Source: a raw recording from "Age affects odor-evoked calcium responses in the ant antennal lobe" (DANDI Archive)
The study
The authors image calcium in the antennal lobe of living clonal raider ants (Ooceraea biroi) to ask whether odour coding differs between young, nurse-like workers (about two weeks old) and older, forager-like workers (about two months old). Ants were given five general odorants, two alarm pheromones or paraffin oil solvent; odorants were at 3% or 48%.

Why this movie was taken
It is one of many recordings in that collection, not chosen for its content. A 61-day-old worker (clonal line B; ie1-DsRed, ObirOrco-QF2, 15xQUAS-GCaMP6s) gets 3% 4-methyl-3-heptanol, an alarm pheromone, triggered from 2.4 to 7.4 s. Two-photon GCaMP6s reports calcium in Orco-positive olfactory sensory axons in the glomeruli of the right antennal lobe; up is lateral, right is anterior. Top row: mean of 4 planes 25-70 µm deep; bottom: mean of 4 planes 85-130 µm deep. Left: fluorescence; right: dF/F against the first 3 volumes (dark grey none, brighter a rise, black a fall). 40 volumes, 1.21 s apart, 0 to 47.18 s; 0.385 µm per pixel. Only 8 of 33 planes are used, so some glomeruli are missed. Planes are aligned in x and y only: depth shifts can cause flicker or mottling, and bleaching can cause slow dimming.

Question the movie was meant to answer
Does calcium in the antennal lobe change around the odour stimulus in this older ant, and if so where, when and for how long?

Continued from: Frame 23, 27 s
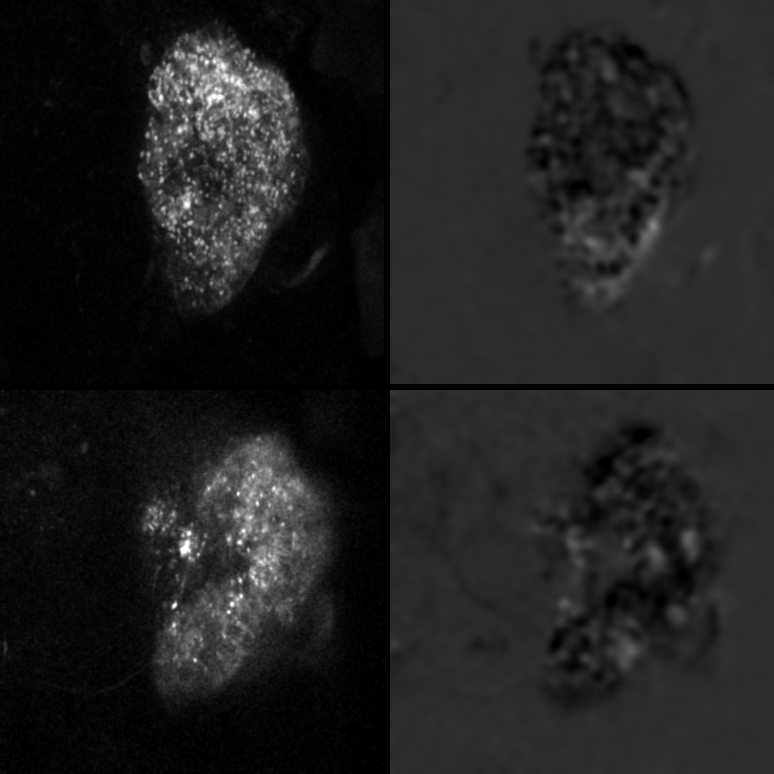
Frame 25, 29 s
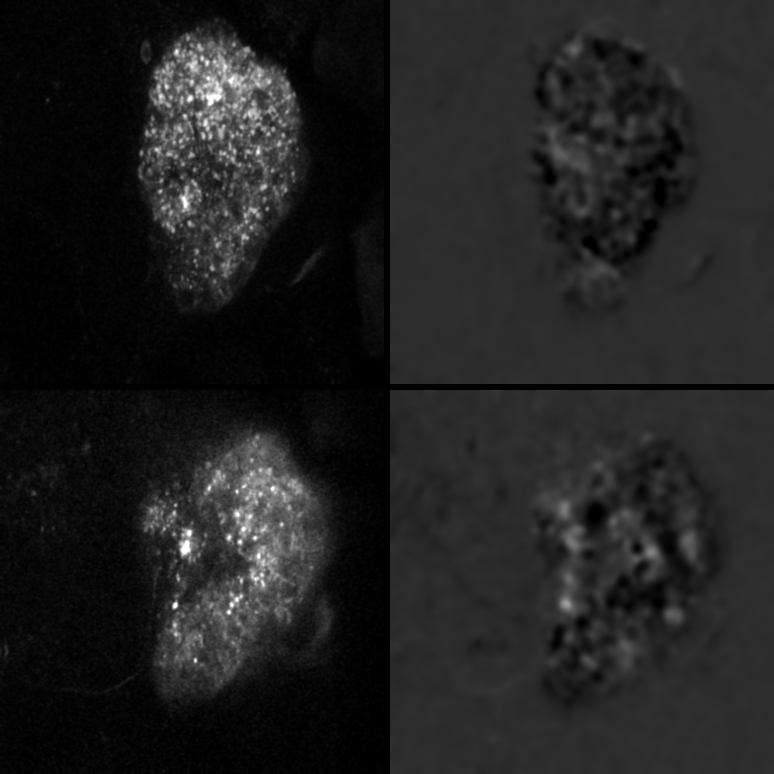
The deep glomerular response persists about 20-21 s after the pheromone ended, with the site anterior to the core now the strongest of the three. That patch rises to about 32% at 28 s and holds about 27% at 29 s, while the anterior-edge site stays above 20% and the medial one between 11 and 16%. The core patch breaks into bands as the tissue shifts, so its apparent gain is probably positional. By 29 s the deep tissue again lies near its starting position, and all three remain visible.

The brain itself swings out and partly back in these two volumes. At 28 s the strand outside the lobe drops below baseline superficially and sharpens in the deep planes, where a bright rim lines the anterior neuropil and the medial lobe darkens, much as in the 4 s jolt. By 29 s the rim has gone and the superficial anteromedial crescent has turned dark. Posterior terminals beside the core brighten at 28 s and are joined by neighbours at 29 s. They lie where a cluster also brightened without pheromone, so drift or spontaneous calcium is as likely there as an odour response.

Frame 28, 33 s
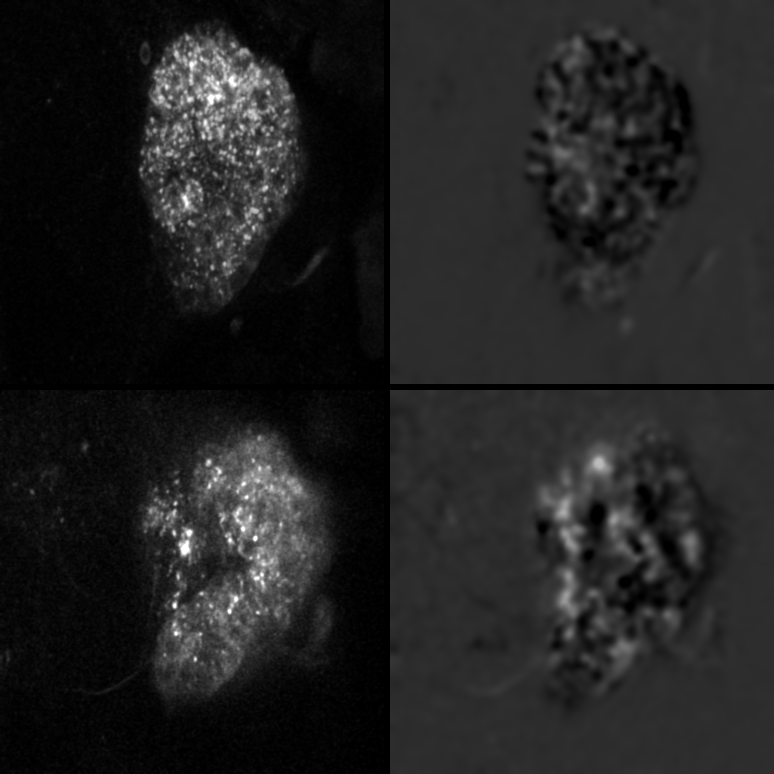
The three responding deep sites remain above baseline 22-25 s after the pheromone ended, while a stronger rise returns elsewhere that fits movement better. The anterior-edge patch holds at about 21% and reaches about 30% at 33 s, the medial one varies between 16 and 28%, and the core patch falls from about 26% to 14%. Slow calcium in the responding terminals explains their persistence, and depth position modifies each one.

The deep posterolateral terminals form a compact rise at 31 s that strengthens by 33 s, with a small cluster of bright puncta. This is not a new site: it rose at 8 and 11-15 s and vanished at 16 s when the tissue shifted. It is strong again as the deep neuropil moves further from its starting pattern, and the posterior terminal column and patches lateral to the core brighten with it while neighbouring puncta darken. Terminals entering the planes therefore explain it better than spontaneous firing or a delayed response, although the rise survives a change in the superficial strand between 31 and 33 s.

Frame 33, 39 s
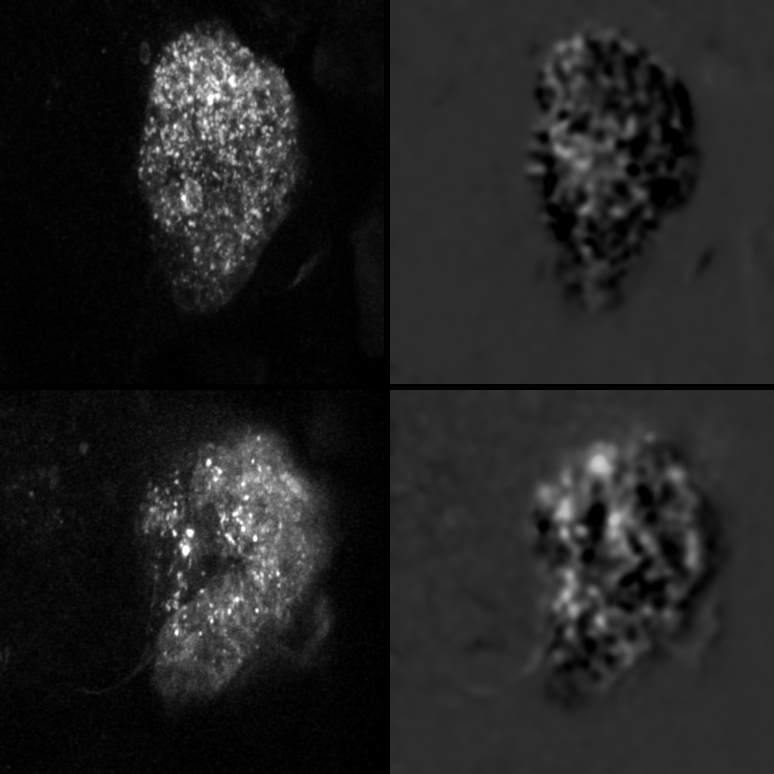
The ant's brain keeps shifting 26-31 s after the pheromone ended, and the deep response is now hard to separate from this motion. The anterior-edge site eases from about 32% at 34 s to about 13% at 36-38 s and recovers to 25% at 39 s. The medial site falls from about 27% to 8% and partly recovers. The core site drops to baseline at 38-39 s, when the deep tissue lies far from its starting position. Calcium may be declining, but the rebounds show that depth sets much of each reading.

The deep posterolateral rise behaves differently from those sites. It strengthens at 34 s, fades sharply by 36 s, returns within one volume at 38 s and is strongest at 39 s. Rises beside the core and dark areas medial to it soften and deepen in step. One active glomerulus would not make its neighbours fall, so shared displacement probably sets most of this swing. The small medial body is in view when the rise is weakest, at 36 s, but was also in view at 33 s when it was clear, so that body alone does not predict it. Spontaneous firing is not excluded.

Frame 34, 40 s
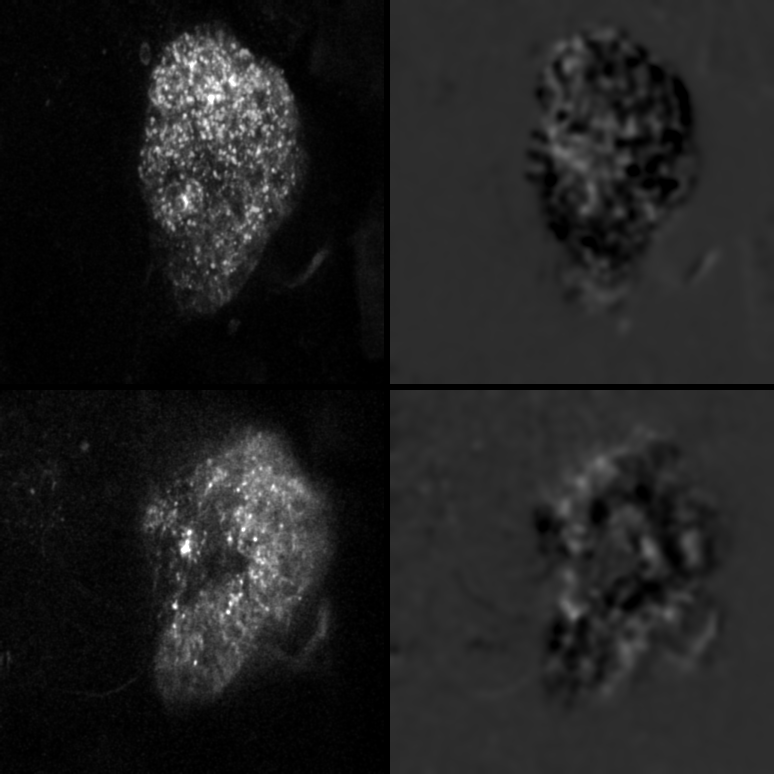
The ant's brain swings back near its starting depth about 33 s after the pheromone ended, and the three responding deep sites reappear together as the strong movement-linked patches collapse. The anterior-edge, core and medial sites are each about 15-19% above baseline. They stand among the clearest rises left in the deep lobe, although dark bands flank the first two. This is a useful check, because tissue close to its original position should show little displacement. A weak, long-lasting calcium elevation is the likeliest reading, from continued firing or lingering odour; incomplete return of the tissue could contribute.

The deep posterolateral rise falls to about a third of its previous level in one volume, the patch lateral to the core disappears, the posterior column shrinks and many bright puncta are lost. Meanwhile the strand outside the lobe recovers superficially and sharpens in the deep planes, and the small medial body returns. GCaMP6s could dim one patch over 1.2 s, but so many losses together fit different axons entering the planes better than several glomeruli falling silent at once.

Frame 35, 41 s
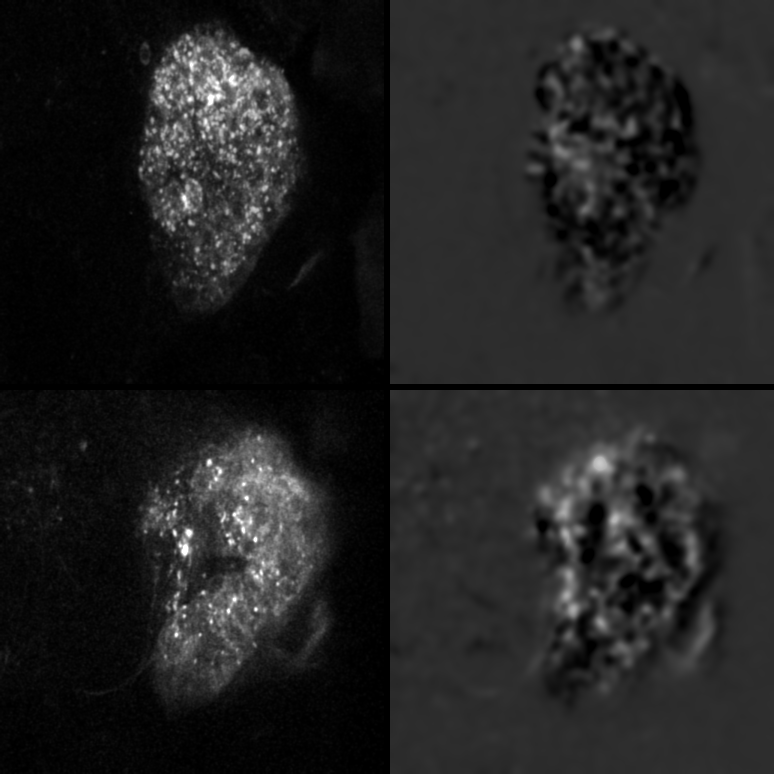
The ant's brain swings away again within one volume, about 34 s after the pheromone ended, and movement once more masks the deep response. The core site falls back to baseline, the medial patch breaks up although its average signal barely changes, and the anterior-edge patch narrows to an arc between dark bands while its level rises to about 25%. Reshaping by depth explains these different changes better than calcium switching in opposite directions within 1.2 s. The earlier, position-matched views remain the better guide to calcium at these sites.

The deep posterolateral terminals regain their rise almost to the 39 s level, and the rise lateral to the core and the posterior terminal column return with it. Bright puncta reappear across these regions while dark areas between them deepen, the small medial body vanishes and the strand outside the lobe broadens in the deep planes. GCaMP6s can rise this fast, but a loss and recovery over two volumes, in step with tissue position, fits the same axons leaving and re-entering the planes better than repeated firing.

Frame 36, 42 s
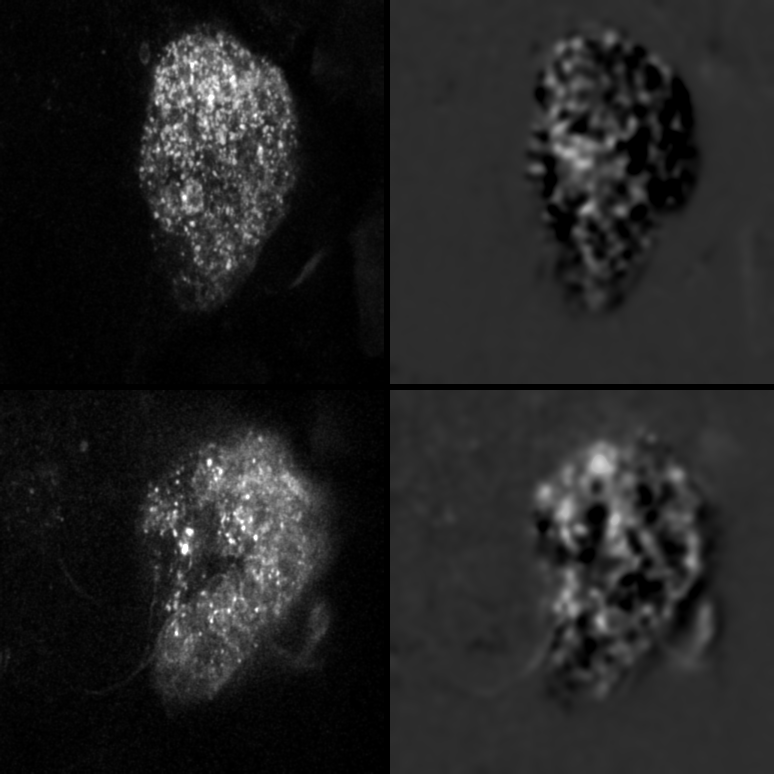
The superficial neuropil now shifts more than the deep neuropil, about 35 s after the pheromone ended, so the ant's brain is probably tilting or deforming rather than moving as one block. The superficial anterior margin falls well below baseline and the posteromedial edge darkens too, while the terminals between them regain the posterior light patch. That patch recurs where it did at 11 and 22 s, again with deepening dark flecks around it, and the bright puncta medial to it dim. Different axon terminals entering the planes explain this better than a delayed glomerular response.

The deep posterolateral terminals strengthen only slightly as the deep tissue moves a little further from its starting pattern, as expected if depth controls them. The thin fibres posterior to the deep lobe are clear again. The anterior-edge response site remains an arc near 27% between dark bands, and the core site stays near baseline. At this position the remaining calcium cannot be separated from displaced tissue.

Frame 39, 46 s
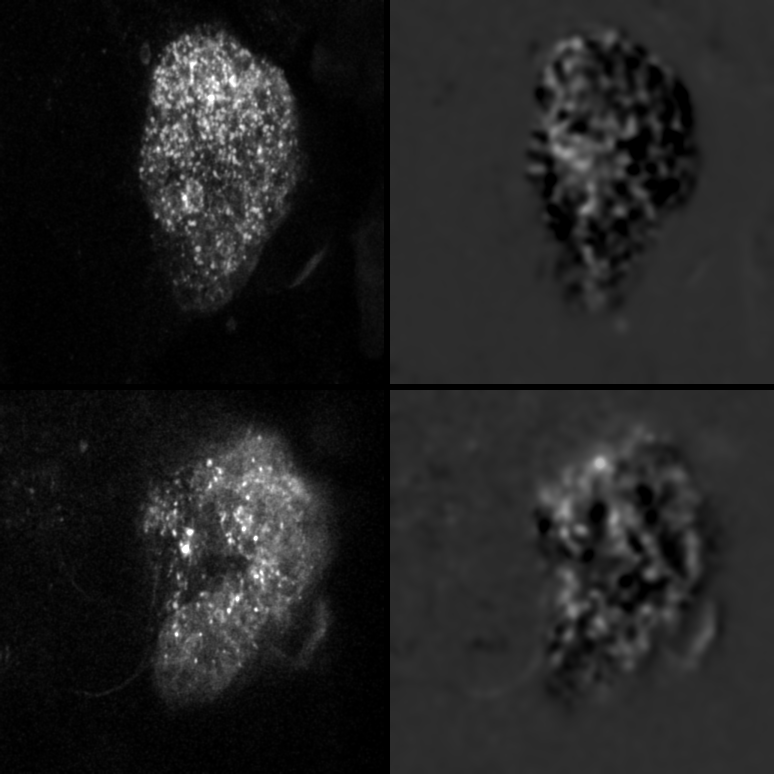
The ant's brain stays near its displaced position until 45 s, then swings partly back by 46 s, about 39 s after the pheromone ended. The deep posterolateral terminals hold a strong rise through 45 s, then shrink toward a small bright centre in one volume. Rises lateral to the core and in the posterior terminal column weaken with them, while the small medial body comes faintly back into view and the strand outside the lobe narrows and fades in the deep planes. This repeats, more mildly, the losses at 36 and 40 s, so terminals leaving the planes explain it better than several glomeruli falling silent together.

The superficial terminals soften earlier, at 45 s, when their posterior patch weakens while the deep rises remain strong. That supports tilt or deformation. At the response sites, the anterior-edge arc eases from about 25% to 16% and the medial patch to about 14%, with the core site near baseline. This would suit calcium nearing the end of its decay, but the simultaneous shift prevents a firm reading.

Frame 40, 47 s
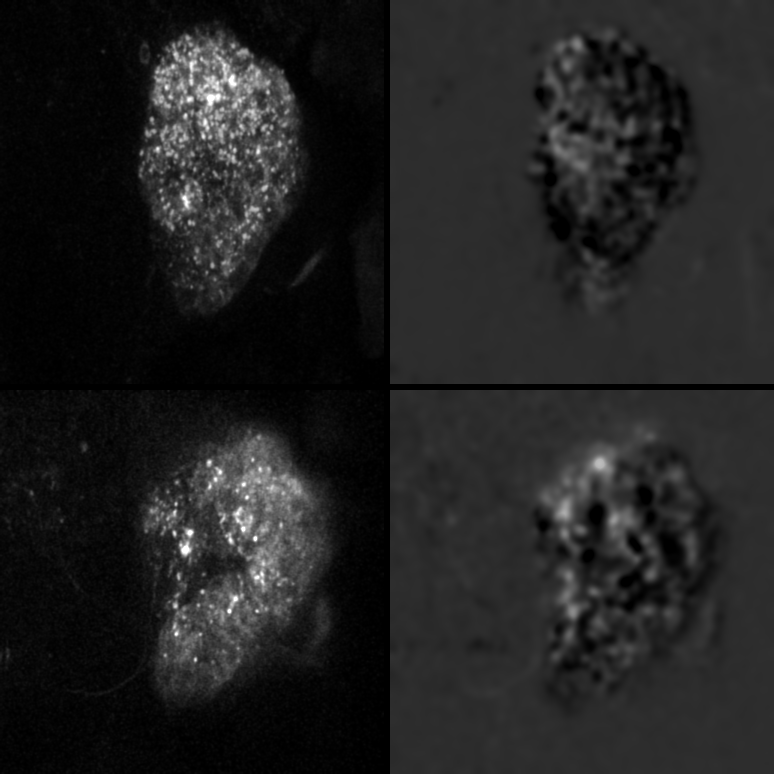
The deep response sites approach baseline in the last volume, about 40 s after the pheromone ended: the anterior-edge arc falls to about 11%, the medial site to about 9% and the core site to about 5%. The arc fades into a darker margin as the strand outside the lobe blurs in the deep planes, so movement contributes to its last step. The small medial body vanishes and the superficial posterior patch softens, while the deep posterolateral rise barely changes.

Over the whole recording, the sensory axons probably did respond. Compact rises at the anterior edge and medial lobe began near 7 s, late in the triggered period, and a smaller one anterior to the core followed by 10 s. They persisted through repeated swings and stayed above baseline when the tissue came back near its starting depth. Their position repeats in another pheromone trial of this ant but not in its paraffin oil trial. Their true amplitude and decay remain uncertain beneath the motion, and other responding glomeruli could lie in unsampled planes. The superficial and posterolateral patches are better explained by displacement.

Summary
Odorant receptor–Orco channels excite antennal sensory neurons, whose axons carry spikes to terminals in antennal lobe glomeruli. Calcium entering those terminals drives transmitter release and brightens GCaMP6s. Before the trigger (0-1 s), the axons showed only mild mottling. By 4 s the brain had shifted in depth; it partly settled at 5 s, then swung repeatedly to the end. Beneath this movement, three compact groups of deep terminals probably responded. Patches at the anterior edge and on the anterior side of the medial lobe rose from about 7 s and peaked near 40% at 13-19 s; a weaker patch anterior to the dark core joined by 10 s. All three outlasted the odour and approached baseline by 47 s. Most other patches followed tissue position: the superficial posterior one (11, 22, 34, 39 and 42-44 s) and the deep posterolateral one, which rose at 8 and 11-15 s, vanished at 16 s and returned from 31 s.

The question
The movie supports a response, with moderate confidence. Calcium probably rose in about three small deep glomeruli, 7-9 µm across. Onset was near 7 s, almost 5 s after the trigger; odour travel probably accounts for part of this, since ethanol in another ant also acted only 3-4 s after its trigger. In volumes where the deep tissue lay close to its starting position, the three sites were still 16-27% above baseline at 17 and 21 s and 15-19% at 40 s. The anterior-edge and medial rises did not track tissue position; the core site did in part. Patches at the same places rose in another pheromone trial of this ant, whereas none rose there with paraffin oil. No superficial patch behaved this way. True amplitude and decay are uncertain because of the motion, unsampled glomeruli may respond too, and one recording cannot compare ages. Clonal raider ant antennae are known to detect this compound (PMC9941220).

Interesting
1. The response outlasted the triggered odour by more than 30 s. Odour lingering in the chamber or on the antenna, prolonged receptor firing, or slow calcium clearance could each do this. Measuring odour at the antenna with a photoionisation detector while recording antennal spikes would separate them.

2. The medial lobe's site reached about 70% in this ant's other trial but only about 40% here. Repeated exposure may change sensitivity, or the planes may cut the glomerulus differently; the second is likelier given the motion. Aligning all 33 planes in depth, with a calcium-independent label in the same axons and known trial order, would test this. Another ant given the same pheromone also showed a compact patch at the deep anterior edge, so the position may be shared.

3. Brain movement began near the trigger, but a paraffin oil trial of this ant shows a similar jolt at 4-5 s and later swings at least as large. An alarm reaction is therefore not needed; air delivery or spontaneous muscle or gut activity would suffice. Blank-air and no-air trials with body video could separate these.

